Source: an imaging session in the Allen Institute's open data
# Inhibition in the visual cortex of a mouse that stopped answering

This mouse was meant to lick for water whenever a flashing picture changed. It took a few free drops in the first minute and then all but stopped licking, answering none of 354 changes. The hour that followed shows what the inhibitory neurons of primary visual cortex do when neither reward nor a trained response accompanies the pictures.

They still marked the changes, and more than a quarter of them became more active when a picture was left out. That looks like surprise. But when the pictures ended, the superficial members of this group stayed active through five minutes of blank screen, as if the pictures had been holding them down. Deeper cells with an almost identical response to a missing picture mostly did not. Meanwhile the mouse ran more and more, and running lost about two thirds of its effect on the inhibitory population.

## The circuit and the experiment

Cortical inhibition comes from several families of interneuron. Parvalbumin (PV) cells respond quickly and inhibit the cell bodies of excitatory neurons. Somatostatin (SST) cells inhibit their dendrites. Cells containing vasoactive intestinal peptide (VIP) mainly inhibit SST cells and are inhibited by them in return. Neurogliaform cells, common in layer 1, spread a slower inhibition. In this adult male mouse the calcium indicator jGCaMP8s was targeted to inhibitory neurons as a whole. The families were therefore seen side by side but without labels, and every family name attached to a cell below is a guess.

Eight planes, 32 to 278 µm deep, were each imaged about eleven times a second through a column 400 µm wide. They held 313 usable interneurons, leaving out cells at the edge of the field and second views of the same cell. Activity is given as a percentage of each cell's baseline fluorescence.

The head-fixed mouse stood on a running disc. Eight natural pictures were shown, each for 250 ms with 500 ms of grey between. One picture repeated several times and then changed, and 186 scheduled showings were omitted. By protocol these pictures were a second set, introduced after training and already seen on an earlier day. Five minutes of grey screen came before the task and five after, followed by ten repeats of a 30-second film. Only three licks were registered after the first 72 seconds of the task.

## Superficial cells that signal a gap stay on for minutes

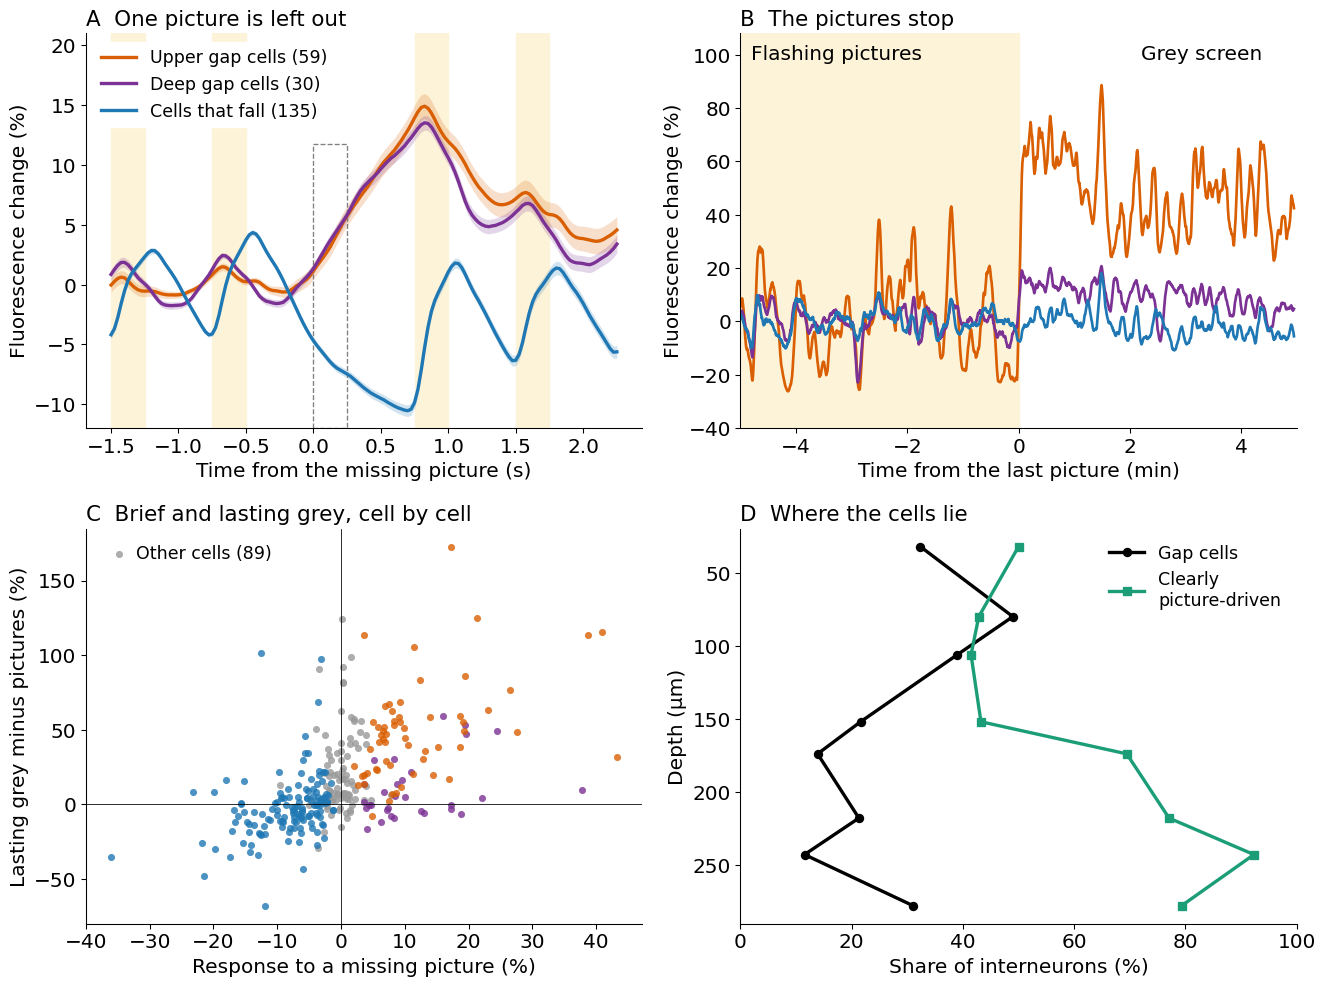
*Yellow marks the pictures, and the dashed box the missing one. Colours in B and C follow A. In B, zero is each group's level before the pictures stopped.*

When a picture was omitted, 89 interneurons (28%) climbed until the next one arrived, by a median of 9%. These are called gap cells here. Another 135 (43%) fell, mostly because they had lost their usual visual drive. A cell's behaviour on one half of the omissions predicted the other half almost perfectly (correlation 0.97). Gap cells rose whether the mouse was still or running, by 11% and 13% on average, and 88 of the 89 did so even without correction for light from the surrounding tissue.

A cell that reports a broken expectation should start when the picture is due and should settle once no picture is expected. Many gap cells failed the first test: 47, or about 30 without the tissue correction, were already climbing during the ordinary grey interval, before anything could be known to be missing.

The 59 gap cells in the upper planes, down to 152 µm, failed the second. When the task ended, 58 of them became more active. At matched running speed the group went from 35% above baseline to 84%, and it was still at 76% in the fifth minute of grey. The typical lasting rise was about five times the response to one omission. In the second half of the task, the group never rose by more than about 6 percentage points from one five-minute period to the next. Of the 59, 55 were also more active in the opening grey period, before that day's rhythm had begun, than a few minutes into the task.

Across all interneurons, the response to one missing picture predicted the response to lasting grey (rank correlation 0.61). Allowing for each cell's sensitivity to running hardly changed this (0.58).

The simplest mechanism is release from inhibition. On this account, each picture recruits interneurons that suppress the upper gap cells, and half a second of grey is too short for recovery. An omission reveals the start of that recovery, and the end of the task reveals the rest. Other work supports this reading and points to VIP cells. They ramp between familiar pictures and through omissions (Garrett and colleagues, eLife, 2020), and they are suppressed by high contrast (Millman and colleagues, eLife, 2020). Electrical recordings in this task likewise found that visual cortical firing ramps through an omission without interruption (Nitzan and Buzsáki, Science Advances, 2025).

Some observations do not fit so neatly. The climb of the gap cells steepened around the time the picture was due, from 11% to 19% per second, so a smaller timed signal remains possible. Lasting grey also raised 75 of the 89 cells that had no omission response, though by less. The film held the upper gap cells at 60%, so not every visual stimulus suppresses them equally. Even the pictures did not always keep them low: they stayed high through the first, rewarded minute, and stood at 73% during running in minutes 20 to 30. The task ended only once, and a return of arousal at that moment may have contributed to the rise.

## Deeper gap cells look the same for one second only

The 30 gap cells at 174 µm and below followed nearly the same curve during an omission, with the same median size. Lasting grey separated them from the upper group. Only 16 of the 30 rose after the task, and the median change was 3 percentage points, against 46 in the upper cells. A few strong cells lift their average in the figure to about 10. Their cell bodies measured larger, 14.6 µm across against 12.4 µm, but the same was true of other cells in the deep planes, which were imaged with a separate beam.

The division is not clean, and it was drawn after seeing the data. The lasting rise shrank gradually with depth, from about 60 points at 32 µm to about 20 at 152 µm, and other interneurons followed the same gradient at a lower level. Several gap cells in the deepest plane did sustain their activity. Still, the same omission response evidently arises in cells with quite different steady behaviour. One guess is that many deep gap cells follow a passing rebound in nearby excitatory neurons, while the upper cells have a steady drive of their own that the pictures mask.

The two depths also differed in their overall makeup. Gap cells formed 37% of the upper interneurons, peaking at 49% at 80 µm, and 20% of the deep ones. Cells clearly driven by pictures, meaning a mean response above ten times its standard error, ran the other way: 44% of upper cells and 78% of deep ones. This fits the known concentration of VIP cells near the top of layer 2/3 and of PV and SST cells further down. The 11 gap cells at 32 µm, however, lie in layer 1, where VIP cells are a minority.

## Running loses its hold on inhibition

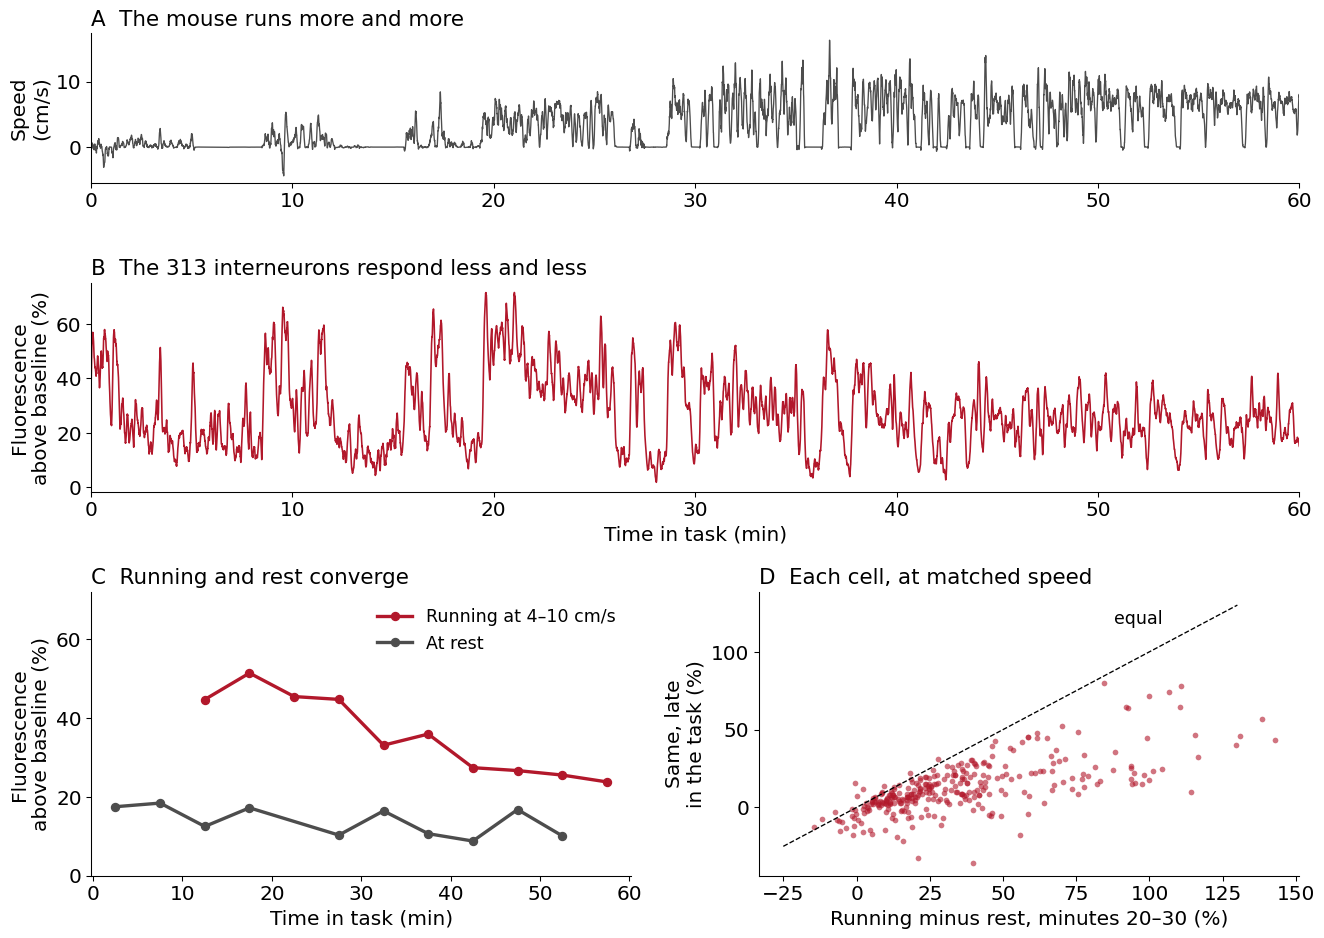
Movement excited 265 interneurons (85%) and suppressed only 11. Ten of those 11 lay at 218 µm or deeper. Such a minority is expected, since some PV and SST subtypes are most active in quiet states (Bugeon and colleagues, Nature, 2022).

The unexpected part was how much the majority changed over the hour. The mouse ran for 11% of the first twenty minutes and 77% of the last twenty. Its early, hesitant movements came with some of the largest surges of inhibitory activity in the task, and its later steady running with much smaller ones. At matched speeds, the running population stood 46% above baseline in minutes 20 to 30 and 24% above baseline in the last ten minutes. The resting level was 10% in the earlier period and 11% late in the task. The effect of running thus shrank to 36% of its earlier size. It declined at every depth, and in 286 of the 297 cells whose earlier running level exceeded their resting level.

A fading image does not explain this well. The focal planes drifted by only 2 to 5 µm, and the decline was also present in cells whose resting brightness increased. Minutes later the film brought the same population back to 49%. Nor did the cells simply tire during longer runs, because the decline was already evident in the first 15 seconds of a bout. Other signals held up better. The response to pictures during running fell by 29%, and the gap cells' omission response did not fall at all.

These interneurons may follow the arousal that accompanies movement more than the movement itself. Cortical noradrenaline axons track brief arousals, whereas acetylcholine axons stay active during locomotion (Reimer and colleagues, Nature Communications, 2016). If running became routine and less arousing, the first kind of input could wane while the second persisted. That is a guess, as no pupil measurement was available, and slow habituation to the pictures could also play a part. Either way, running speed alone was a poor guide to how active the inhibitory cells were.

## Each picture recruits early and late inhibition

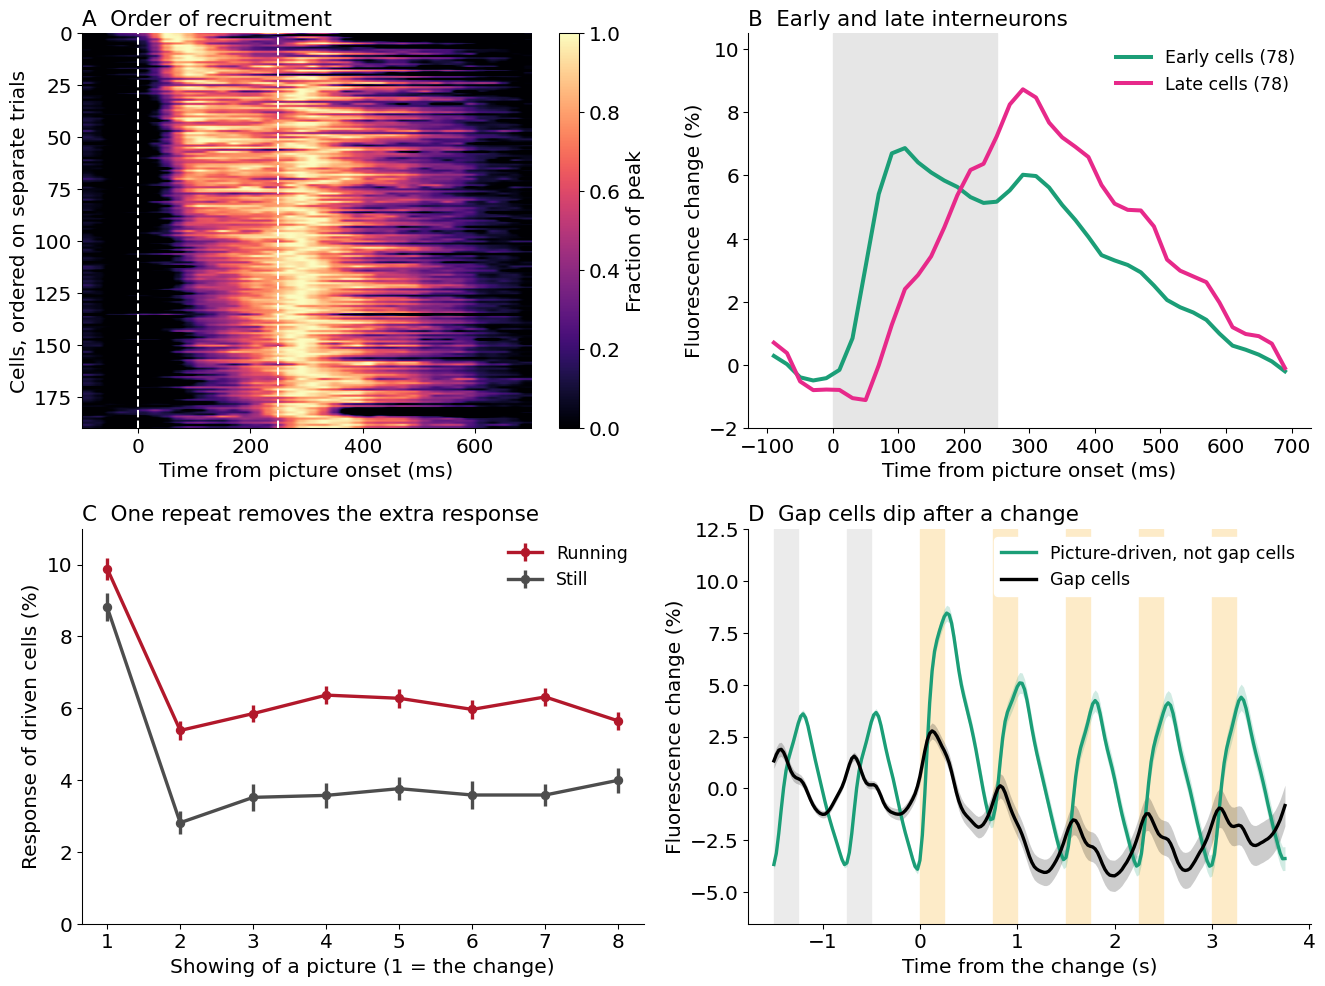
*Dashed lines in A and shading in B mark the picture. In D, grey bars are the old picture and yellow bars the new one.*

The 190 clearly driven cells were broadly tuned: 145 responded to at least seven of the eight pictures. Yet a cell's best picture typically evoked about four times the response of its worst. These preferences were enough, taken with the rest of the population, to identify the picture on 74% of held-out showings, where chance is 12.5%.

The cells differed a great deal in timing. Seventy-eight early cells reached half their peak within 80 ms, with a median of 61 ms. On average they peaked near 100 ms, sagged while the picture was still on and rose again as it disappeared. Another 78 took more than 130 ms, with a median of 173 ms, and went on rising until just after the picture disappeared. The remaining 34 lay between. Cells kept their place in this order on separate sets of trials (rank correlation 0.91), and the groups stayed apart in both rest and running. Early and late cells were intermingled, with no steady trend in depth. At 278 µm, nearest the thalamic input layer, 17 of 23 driven cells were early, but in the plane just above only 5 of 24 were.

The order belongs to the cells, since the tissue around the two groups differed by only 12 ms. The size of the delay is less certain. It fell from about 110 ms to about 80 ms without background correction, and also after an omission, when calcium from the previous picture had cleared. The cells may form a continuum and not two distinct classes.

Known synapses offer a likely cause. Excitatory inputs to fast-spiking PV cells weaken during a burst, whereas those to SST cells strengthen (see Hayut and colleagues, PLoS Computational Biology, 2011). If early cells are mostly PV and late cells mostly SST, inhibition shifts from cell bodies towards dendrites within a single quarter-second picture.

## The circuit marks changes that the mouse leaves unanswered

A new picture evoked a 9.7% response in the driven cells, against 5.2% for a well-repeated one. All eight pictures showed this advantage. In all, 192 interneurons responded significantly more to a change, and almost none responded less. The extra rise was gone by the second showing, although leftover calcium somewhat exaggerates that drop.

A weighted sum of the interneurons' responses detected 70% of held-out changes while mistaking 5% of repeats for changes. Running speed carried essentially no such information. Whatever kept this mouse from licking, the evidence it needed was present in its visual cortex.

Changes stood out more when the mouse was still, at 2.4 times the repeat response, than when it ran, at about 1.7 times. Running enlarged the response to repeats proportionally more than the response to changes, though running and time in the session are entangled here.

The probable mechanism is adaptation of the inputs that carry each picture, so that a new picture arrives through rested synapses. In keeping with this, the same weighted sum mistook 40% of unchanged pictures for changes when they followed an omission, or about 20% after allowing for the extra time that calcium had to clear. A longer rest partly imitated a new picture.

Gap cells rose briefly at a change and then fell. Between one and two seconds afterwards they lay about 3% below their usual level, and 50 of the 89 dipped significantly. The dip persisted, somewhat smaller, when the mouse was still. Gap cells therefore climbed after one unpredictable event and sank after another, which is awkward for a general surprise signal. Inhibition recruited by the new picture is one guess at the cause, although larger responses to a change did not bring deeper dips.

## Three cells reach full activity long after the rest

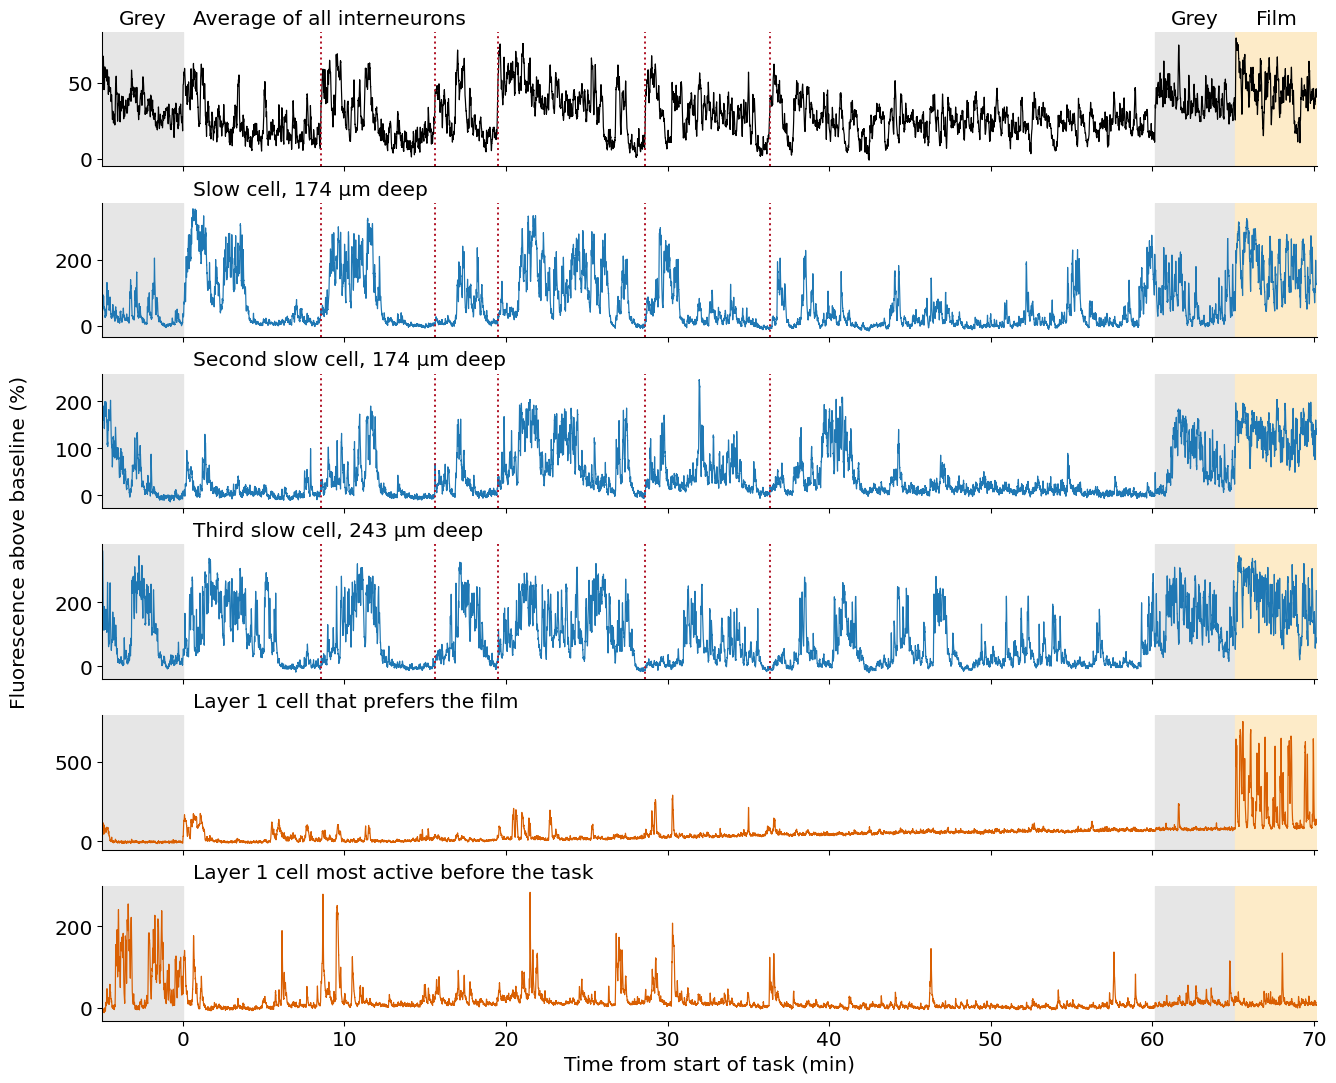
*Red dotted lines mark five occasions when the mouse began to move after a quiet spell.*

Three interneurons, two at 174 µm and one at 243 µm, alternated between low activity and episodes in which their fluorescence roughly tripled. Their longest episodes lasted three to five minutes. On five occasions when the mouse began moving after a quiet spell, the typical interneuron became strongly active in 1.4 seconds. These three also rose within seconds, by an ordinary 20% or so, but their large episodes followed only after a median of 25, 29 and 58 seconds. Only 11 cells in the whole population took 20 seconds or more.

The three often switched at different moments (correlations of 0.36 to 0.53), which argues against a shared movement of the tissue. They were also capable of faster signalling, because all three followed the film reproducibly.

Some interneurons, especially neurogliaform cells, are known to sum their activity slowly and then fire persistently, including in the living brain (Suzuki and colleagues, Frontiers in Cellular Neuroscience, 2014). These cells might be doing so naturally, or might be responding to a slowly accumulating neuromodulator. Both ideas are speculation. The three were picked for being extreme, and unusual calcium handling cannot be excluded without recording their spikes.

## Almost no interneuron ignores the screen

Only nine interneurons had no detectable average response to either the pictures or their omission, and seven of those followed the film. Overall, 299 of the 313 followed it more reproducibly than chance allows, with a median correlation of 0.84 between alternate repeats. They included 57 of the 64 cells whose average picture response was below 1%. Just one cell showed no effect of pictures, picture identity, changes, omissions or film.

Layer 1 held two striking extremes, shown in the bottom rows of the figure. One cell was quiet for most of the task and then reached about 700% above baseline during the film, more than twice its largest earlier burst. Another was intensely active during the opening grey screen, gave only scattered bursts afterwards, and did not follow the film. It stayed largely quiet when the same grey screen returned an hour later, so its activity probably reflected the state of the animal.

Interneurons pool input from many neighbours, which probably explains why a rich, moving scene reaches nearly all of them, although some of the film's effect could come through movements or arousal that it evokes. In this column, a cell that seemed unresponsive had usually just not been shown the right thing.

## What this session adds

In this one mouse, the responses of interneurons to changed and missing pictures persisted for an hour without reward or report. Adaptation and release from inhibition could explain much of both, without a prediction of what should come next. The session cannot show that one group of cells actually inhibits another, or why the mouse stopped licking. It does make a testable forecast: if these cells are later identified by their genes, the upper gap cells that stayed on through the grey screen should be rich in VIP cells, at least below layer 1, and the deeper gap cells should mostly be something else.

